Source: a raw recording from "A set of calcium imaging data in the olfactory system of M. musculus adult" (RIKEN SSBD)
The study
Two-photon calcium imaging of the olfactory system in living adult mice, from sensory neurons to mitral/tufted cells. The collection compares activity during nasal airflow (natural breathing, artificial sniffing or continuous flow) and during odors at several dilutions.

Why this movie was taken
It is one odor trial, enanthaldehyde at 1:100 (dilution inferred from the file name), in a tracheotomized mouse with artificial sniffing, one cycle per 0.6 s (inferred). GCaMP3 (brighter when calcium rises) is imaged in the olfactory bulb, in mitral/tufted cells, inferred to be their dendrites in glomeruli. Both panels show the same 509 x 509 µm field, 1.99 µm per pixel. Left: fluorescence in gray. Right: dF/F against the mean of 48-53 s; black no change, red +30%, yellow +80%, white +150% or more, blue -25%, cyan -50%. There are 88 frames, 0.429 s apart, each a 3-frame running mean, covering 39.9-77.3 s of an 81 s recording. Stimulus times are not recorded; onset near 55 s is inferred from other trials and the offset is unknown. No motion or bleaching correction; single sniffs are not resolved, and fast flicker or banding may be aliasing.

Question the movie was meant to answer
Does calcium signal change across the field around the presumed odor time, and if so where, in which direction, and for how long?

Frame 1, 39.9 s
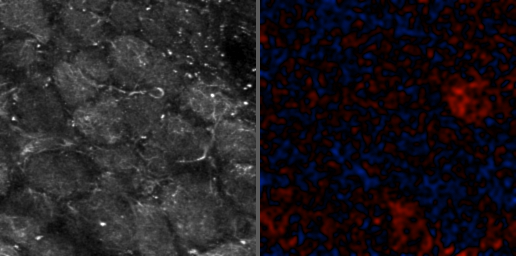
Mitral and tufted cells each send a primary dendrite into a glomerulus, where it branches into a tuft and receives glutamate from the axons of sensory neurons that mostly share one odorant receptor. Periglomerular and short-axon cells surround and inhibit these tufts. The GCaMP3 fluorescence shows this layout: rounded tuft fields, mostly some 60-130 µm across, are packed between darker gaps that probably hold unlabelled interneurons, glia and vessels, and a few brighter processes, probably dendrites, run between or into them. Depolarization admits calcium through voltage-gated channels and NMDA receptors, so brightening reports excitation, while dimming can report inhibition or lost drive. In other work, pressure from airflow alone also drives sensory neurons, which are mechanosensitive (PMC8007577), so artificial sniffing can give glomeruli a rhythm before any odor. The trial asks which glomeruli the aldehyde then excites or suppresses.

About 15 s before the presumed onset, most glomeruli sit within a percent or two of their reference level. One glomerulus, entered by a thick branching dendrite, is on average about 10% above its own 48-53 s mean, with patches to about +24%, and another toward the opposite side is raised by about 5%. Their tufts are probably carrying airflow-driven or spontaneous activity, though a single frame cannot exclude slow drift or bleaching.

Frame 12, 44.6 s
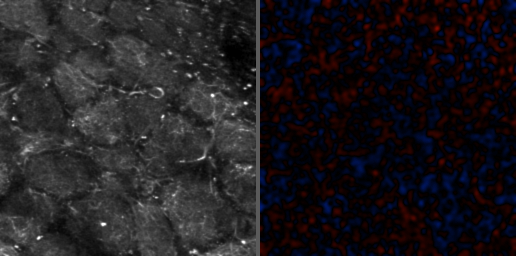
The two raised glomeruli lose their excess calcium before any presumed odor, each on its own schedule. The tuft fed by the thick branching dendrite falls from about +10% to +2% within a second, and is back at reference by 42.0 s. The second glomerulus fades almost completely by 40.8 s, then becomes active again: it rises to about +8% at 43.3 s, more than at the start, and is down to +3% by 44.6 s. So rapid and local a fall, and a rise in between, argue against the bleaching raised earlier. They fit brief bursts, with pumps and exchangers clearing calcium from the dendrites while GCaMP3 unbinds it; the frame averaging hides the true decay rate.

Because the first tuft brightened across most of its glomerulus, its sister cells were probably active together. In other work, gap junctions, glutamate spillover and external tufted cells synchronise them. Whether airflow or spontaneous bursting started it cannot be told. The other glomeruli change by only a few percent.

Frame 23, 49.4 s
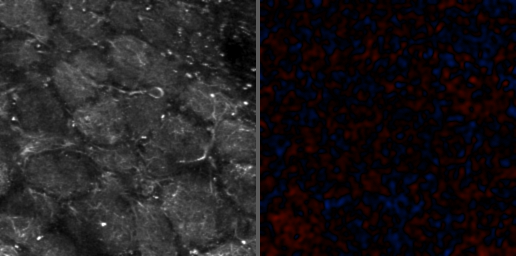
The mitral and tufted dendrites in the glomerulus fed by the thick branching dendrite apparently become active again, still before the presumed odor. Calcium there rises across much of the tuft at 47.2-47.6 s, averaging about +5% with spots to +15-19%, and stays weakly raised, at +3-4%, to 49.4 s. Its recurrence in the same place supports the earlier reading of bursts rather than drift. Paired bright and dark stripes just beside the tuft at 47.2 s show that the tissue also moved slightly, so the change along the adjoining dendrite is less secure than the one filling the tuft. External tufted cells, which burst intrinsically in other work, could be driving it, but sniff-driven input aliased by the slow frame rate remains possible.

A much smaller site, probably part of a tuft or a juxtaglomerular process, is raised on and off from 45.5 to 48.5 s, peaking near +15-19%. At 49.4 s a glomerulus on the opposite side is raised by about 5%, too little to call a response. The quieter look from 48 s is partly expected, because these frames belong to their own reference. No glomerulus shows lasting suppression.

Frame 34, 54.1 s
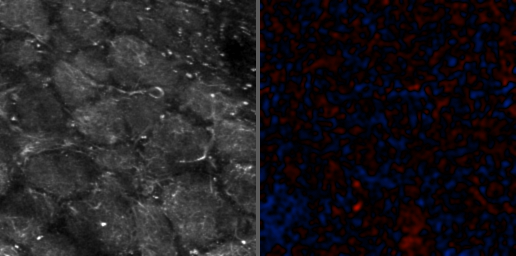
The mitral and tufted tufts keep fluctuating by a few percent, each glomerulus on its own schedule, with no field-wide odor response yet. The glomerulus weakly raised at 49.4 s is back near reference at 50.2 s, then wavers between reference and about −4%, lowest at 51.5, 53.2 and 54.1 s. These dips could be withdrawn drive or inhibition from periglomerular cells, but its earlier rise is part of the reference and exaggerates them. The glomerulus fed by the thick branching dendrite falls to about −4% at 51.1 s and recovers by 51.9 s. This is too brief to call suppression, and sniff rhythm aliased by slow sampling could produce it.

A streaky glomerulus, the second of the two that were active at 39.9 s and the one that burst again at 43.3 s, rises once more to about +7% at 53.7 s and +6% at 54.1 s. Such repeats suggest a tuft with ongoing intermittent drive. Two small sites in the neighbouring tissue, probably on a thin dendrite or juxtaglomerular process, appear at 53.7 s and peak near +15-20% at 54.1 s. These changes precede the presumed odor, but since its onset is only inferred, an early response cannot be excluded.

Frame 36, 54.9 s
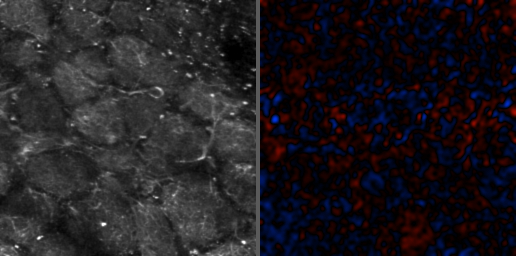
The mitral and tufted tufts show no clear odor response yet, and the activity under way before 54.1 s simply carries on. The streaky glomerulus stays weakly raised through 54.9 s, now for well over a second, so its sister dendrites are probably receiving continued drive or firing in repeated bursts. The glomerulus that had dipped below reference is dimmest around 54.5 s and partly recovers by 54.9 s, which suits a temporary loss of drive or periglomerular inhibition better than steady bleaching. Calcium at the two small sites nearby fades over the same interval, as expected if pumps clear it after a short local event.

At 54.9 s, rises and falls lie side by side along bright processes across the middle of the field, including the thick branching dendrite. This pairing probably means that the tissue shifted slightly, so it should not be read as excitation beside inhibition, or as odor onset.

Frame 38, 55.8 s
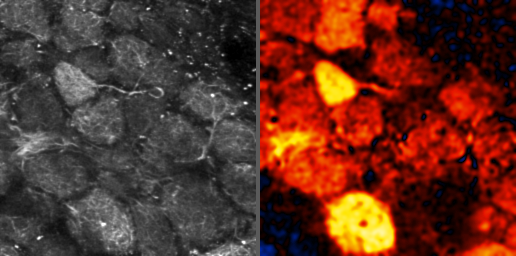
Mitral and tufted cells across much of the field are now strongly excited, almost certainly by enanthaldehyde reaching the nose. At 55.4 s calcium rises about 30-40% through most of one large glomerulus, and by some 20% in two others lying in the same band of the scan. By 55.8 s the large one exceeds +80%, a wedge-shaped tuft with its thin process and a fibrous glomerulus reach about +80% at their strongest, and many others rise 25-50%. Within the large glomerulus at 55.4 s the rise is nearly absent at one side and grows across the tuft toward the side scanned last. The scan therefore probably crossed it just as the odor drive arrived, within roughly a tenth of a second, and its lead over the other glomeruli need not be physiological.

Sensory neurons carrying aldehyde-sensitive receptors are probably releasing glutamate, and each tuft fills edge to edge because sister cells share that input. Sharp borders, and neighbours still near reference, rule out a shift or brightness change as the main cause; some weak rises could be out-of-focus light. The streaky glomerulus beside the strongest responder is still near +7%, as before, so its earlier activity was probably not an early odor response.

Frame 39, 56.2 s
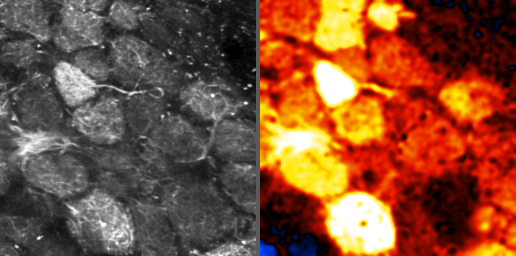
Enanthaldehyde drive to the mitral and tufted tufts is now strongly graded between glomeruli. Calcium in the large glomerulus, the wedge-shaped tuft and the core of the fibrous one reaches or passes +150%, the display's ceiling, while several others climb to roughly +60-110%. Much of this apparent build-up is the three-frame averaging: most of these tufts probably made the greater part of their rise within a single scan, about 0.4 s. One dim glomerulus beside the wedge is genuinely later. It was near reference at 55.8 s and is now at about +50%, which its neighbours' onset cannot explain. The ranking probably reflects how well each receptor binds the aldehyde, and the delay weaker or indirect drive, both shaped further by local inhibition.

Calcium also reaches about +70-80% along the near part of the wedge's process, presumably carried by dendritic depolarization, but its far loop changes little and may belong to another cell.

One large glomerulus stays near reference, so not every tuft is recruited. A patch at the field's corner falls to about −20%, having begun to dip at 55.8 s with the first widespread responses, so odor-evoked inhibition is a likely cause.

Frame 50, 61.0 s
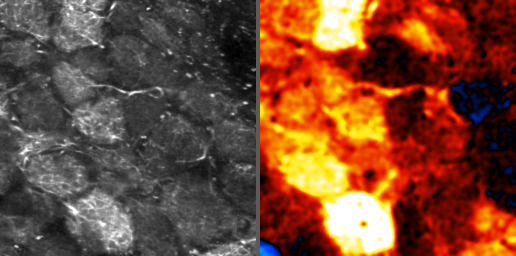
Glomeruli now diverge: the enanthaldehyde response peaks in most mitral and tufted tufts near 57.1 s, after which some hold their calcium while others lose it. The large strongest responder stays near the +150% ceiling, but its raw fluorescence shows the gain already sagging by about an eighth. The wedge-shaped tuft starts losing calcium behind the ceiling by about 58.4 s, then drops quickly to about +60% at 61.0 s. The glomerulus fed by the thick branching dendrite fades steadily from about +90% to reference or just below, while spots and a thin process on its rim stay raised, so different cells probably supply them.

Receptor adaptation, depression of transmitter release or periglomerular inhibition could end these responses. Since decay is staggered, and a narrow glomerulus climbs slowly from about +10% at 56.2 s to nearly +60% at 60.5 s, simple odor removal fits poorly. The corner patch deepens to nearly −30% while most tufts are excited, which a field-wide change cannot explain and inhibition can.

Along the wedge's process the near part falls with its tuft from about +120% to +40%, while the middle stretch keeps about +70% and a fainter far extension about +35-40%. Both were raised by 56.7 s, so they suggest a second, longer-active dendrite rather than calcium spreading outward.

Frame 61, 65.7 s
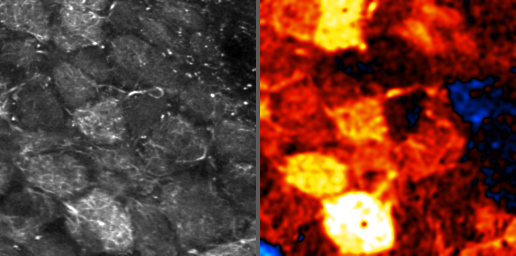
Enanthaldehyde-driven activity is still fading unevenly, leaving a smaller set of persistently excited mitral and tufted tufts. The wedge-shaped tuft falls from about +60% to +15%, and the fibrous strip beside a strong oval glomerulus loses most of its calcium by about 63 s. The oval glomerulus itself eases only from about +100% to +80%. The large strongest responder remains mostly near the ceiling, though its raw gain slips by about a further fifth, while another former ceiling responder slides to about +90%. GCaMP3 normally decays within about a second, so calcium held this long probably means continuing receptor input or dendritic firing.

Along the wedge's process, the near part fades with the tuft but a bright middle stretch stays near +65%, strengthening the case for a second cell.

The glomerulus fed by the thick branching dendrite settles about 7% below reference, with patches to −13%, and the corner patch stays near −30%. Inhibition or lost baseline drive could do this, though bleaching or a focus shift may contribute to the shallower deficit. A tuft beside the central responder falls to reference or slightly below. A round neighbouring glomerulus rises from about +17% to +26%, so the decline is not field-wide.

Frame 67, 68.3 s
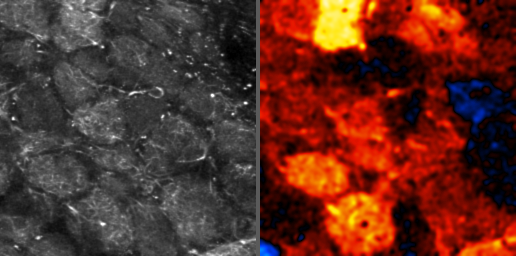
The odor-driven state switches at about 67.8 s, some 12 s after the response began, and enanthaldehyde drive to the most persistent mitral and tufted tufts is probably ending. The large strongest responder is still near +125% at 67.4 s, then drops to about +95% at 67.8 s and +50% at 68.3 s, while a dendrite entering it and a curved process inside remain higher. The oval glomerulus falls with it, from about +75% to +50%, and the central responder and the bright middle stretch of the wedge's process also dim. Unlike the earlier staggered decays, this shared, rapid fall suits odor removal; frame averaging smears its timing.

Other tufts turn upward at the same moment. The strong glomerulus at the opposite edge, which had been sliding to about +78%, climbs to +95%, and one strip of the narrow glomerular region near it jumps from about +40% to +70%. A large dim tuft near the strongest responder rises from about +12% to +19%. Opposite turns at one time suggest that removing the odor also lifted inhibition from some glomeruli, or gave them an OFF response; in other work about 2% of glomeruli respond to odor offset (PMC3578271).

Other neighbours slip toward reference, and the deficits of the corner and the thick-dendrite glomerulus persist.

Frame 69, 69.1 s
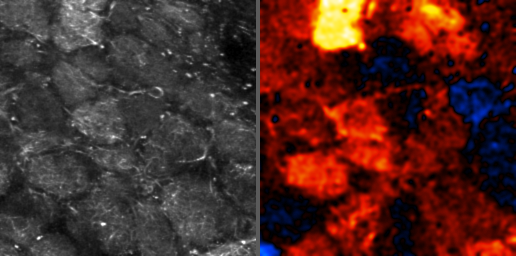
Calcium continues to clear from the large strongest responder, while the tufts that turned upward keep rising or hold. The strongest responder's fill drops from about +50% to +28% by 68.7 s and +20% by 69.1 s, leaving a branching set of processes near +40%. These probably belong to dendrites that are still active or clear calcium more slowly than their neighbours. The oval glomerulus falls to about +35% by 68.7 s and then levels off, while the central responder holds near +25-30%. The middle stretch of the wedge's process collapses from about +40% to +10%, so the cell it belongs to ends with the strongest responder rather than with the wedge.

The strong glomerulus at the opposite edge reaches about +105% at 68.7 s and the narrow strip near it nearly +80%. Lifted inhibition or an OFF response could produce this rise as the odor leaves; residual odor at a high-affinity receptor, or self-sustained dendritic bursting, could also maintain calcium there, though neither alone explains an increase.

The large dim tuft slips back to about +10%, so any release from inhibition was brief. Patches slightly below reference widen in several areas, fitting inhibition or lost baseline drive, though slow drift may contribute.

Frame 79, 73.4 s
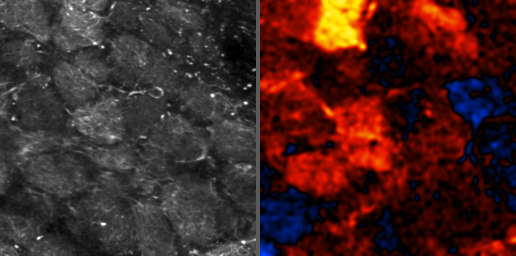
Mitral and tufted cells have settled into a slow, uneven aftermath of the odor response rather than returning together to baseline. The large strongest responder keeps emptying: by 71.3 s most of its fill is near +10%, while one branching process stays around +30%, supporting separate dendritic activity or slower calcium clearance. The strong glomerulus at the opposite edge stops climbing and declines steadily from about +100% to +75-80%. The central responder holds near +30%, and the oval glomerulus eases from about +35% to +23%, so some input or self-sustained firing probably continues in these tufts.

A streaky process at the field's edge becomes more active again. It had kept some +30% late in the odor response, sank to about +18% when the strongest responder fell, and now regains about +35% by 71.7 s. This looks like a rebound in a dendrite that had already responded, rather than a newly recruited one.

The tuft-sized area beside the oval glomerulus drifts to about −7%, hardly deeper than its dips before odor, so it is weak evidence for inhibition. The corner patch recovers from about −25% to −17%, consistent with inhibition wearing off, while the thick-dendrite glomerulus stays some 7-8% below reference.

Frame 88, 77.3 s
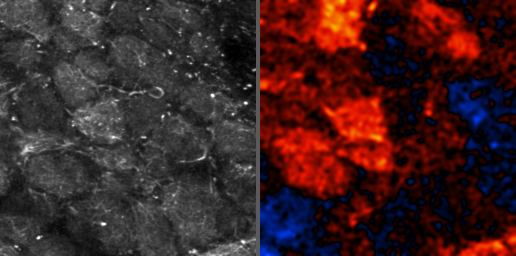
The mitral and tufted tufts end the movie still out of step: one long-lasting odor response keeps weakening while another tuft becomes active again. The strong edge glomerulus declines steadily, from about +75% at 73.4 s through +65% at 75.2 s to +43-50% at the end. It has therefore been running down since about 70 s, after the strongest responder collapsed, so a single odor offset did not silence both at once. Fading sensory input or slowly failing self-sustained firing could explain the gradual end.

The fibrous tuft beside the oval glomerulus, which lost most of its odor signal by about 63 s, refills from about +8% at 74.3 s to +28% at 77.3 s, and its dendrites brighten in raw fluorescence too. In a second trial of the same odor this tuft refills after nearly the same delay, so a chance burst or focus shift is unlikely; a late, stimulus-locked reactivation fits better, by a route the movie does not show.

The central responder stays near +30% and the oval glomerulus near +21%. The thick-dendrite glomerulus (about −7%), the tuft beside the oval one (−10%) and the corner patch (about −15%) are still below reference. Recovery is therefore incomplete about 22 s after the response began, though slow drift may contribute.

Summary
Sensory neurons that mostly share one receptor drive sister mitral and tufted dendrites within each glomerulus, and local interneurons restrain them. GCaMP3 reports the resulting calcium. From 39.9 to 54.9 s, single tufts fluctuated by 5-10% on their own schedules. One, entered by a thick branching dendrite, was raised at 39.9 s and again near 47 s; a streaky one was raised at 39.9, 43.3 and 53.7 s.

From 55.4 s enanthaldehyde almost certainly excited many glomeruli together, most rising within about half a second. The strongest passed +150% while a few areas stayed near reference, as expected if receptors differ in affinity, and a corner patch dimmed. Most tufts peaked near 57.1 s, then diverged. The thick-dendrite tuft was back at reference by 61.0 s, and the wedge-shaped tuft fell from about 58.4 s. At about 67.8 s the strongest responder and the oval glomerulus fell together while the strong edge glomerulus and a narrow strip rose, probably marking odor offset. The edge glomerulus then declined slowly from about 70 s. At 77.3 s the central and oval glomeruli remained near +30% and +20%, a fibrous tuft had refilled, and other areas stayed below reference.

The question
Yes: calcium rises across much of the field close to the presumed onset, first clearly at 55.4 s. Rises fill discrete glomeruli, from about +30% to beyond +150% (55.8-57.1 s). They last about 5 s (thick-dendrite tuft), about 12 s (strongest responder) or beyond 20 s (edge glomerulus). Decreases are few. The corner patch falls to between −20% and −30% with the odor response and partly recovers by 75 s; the thick-dendrite glomerulus settles only 6-8% below reference, after its excitation.

The movie answers well for where, direction and relative duration. A second trial of the same odor repeats almost the whole pattern, including its stagger and both of these decreases, about 0.4 s earlier, whereas the pre-odor fluctuations do not repeat. The response is therefore stimulus-locked. Without a blank, airflow switching cannot be separated from odor; stimulus times are unrecorded and the display ceiling hides some peaks.

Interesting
1. The thick-dendrite glomerulus was active before odor, reached about +90%, then stayed 6-8% below reference (11-13% in the second trial). Odor may silence its ongoing drive or recruit lasting inhibition. Confidence is high for the sequence, low for the cause: fine structure stays sharp, against a focus shift, but bleaching is uncorrected. A calcium-insensitive reference label, then GABA receptor blockers, would test this.

2. At about 67.8 s some tufts collapsed while others brightened. Odor removal may release inhibited glomeruli or evoke OFF responses, which are rare in other work (PMC3578271). Confidence is high for the opposite turns, moderate for offset as their trigger, low for the mechanism. Varying odor duration while imaging sensory terminals and dendrites would separate these.

3. Branching processes outlasted their surroundings in the strongest responder (69.1-73.4 s), and a middle stretch of the wedge's process outlasted its tuft, then ended with the strongest responder. Sister cells may differ in excitability or clearance, or separate cells may overlap. Confidence is moderate. Sparse labelling with faster volumetric imaging would test this.

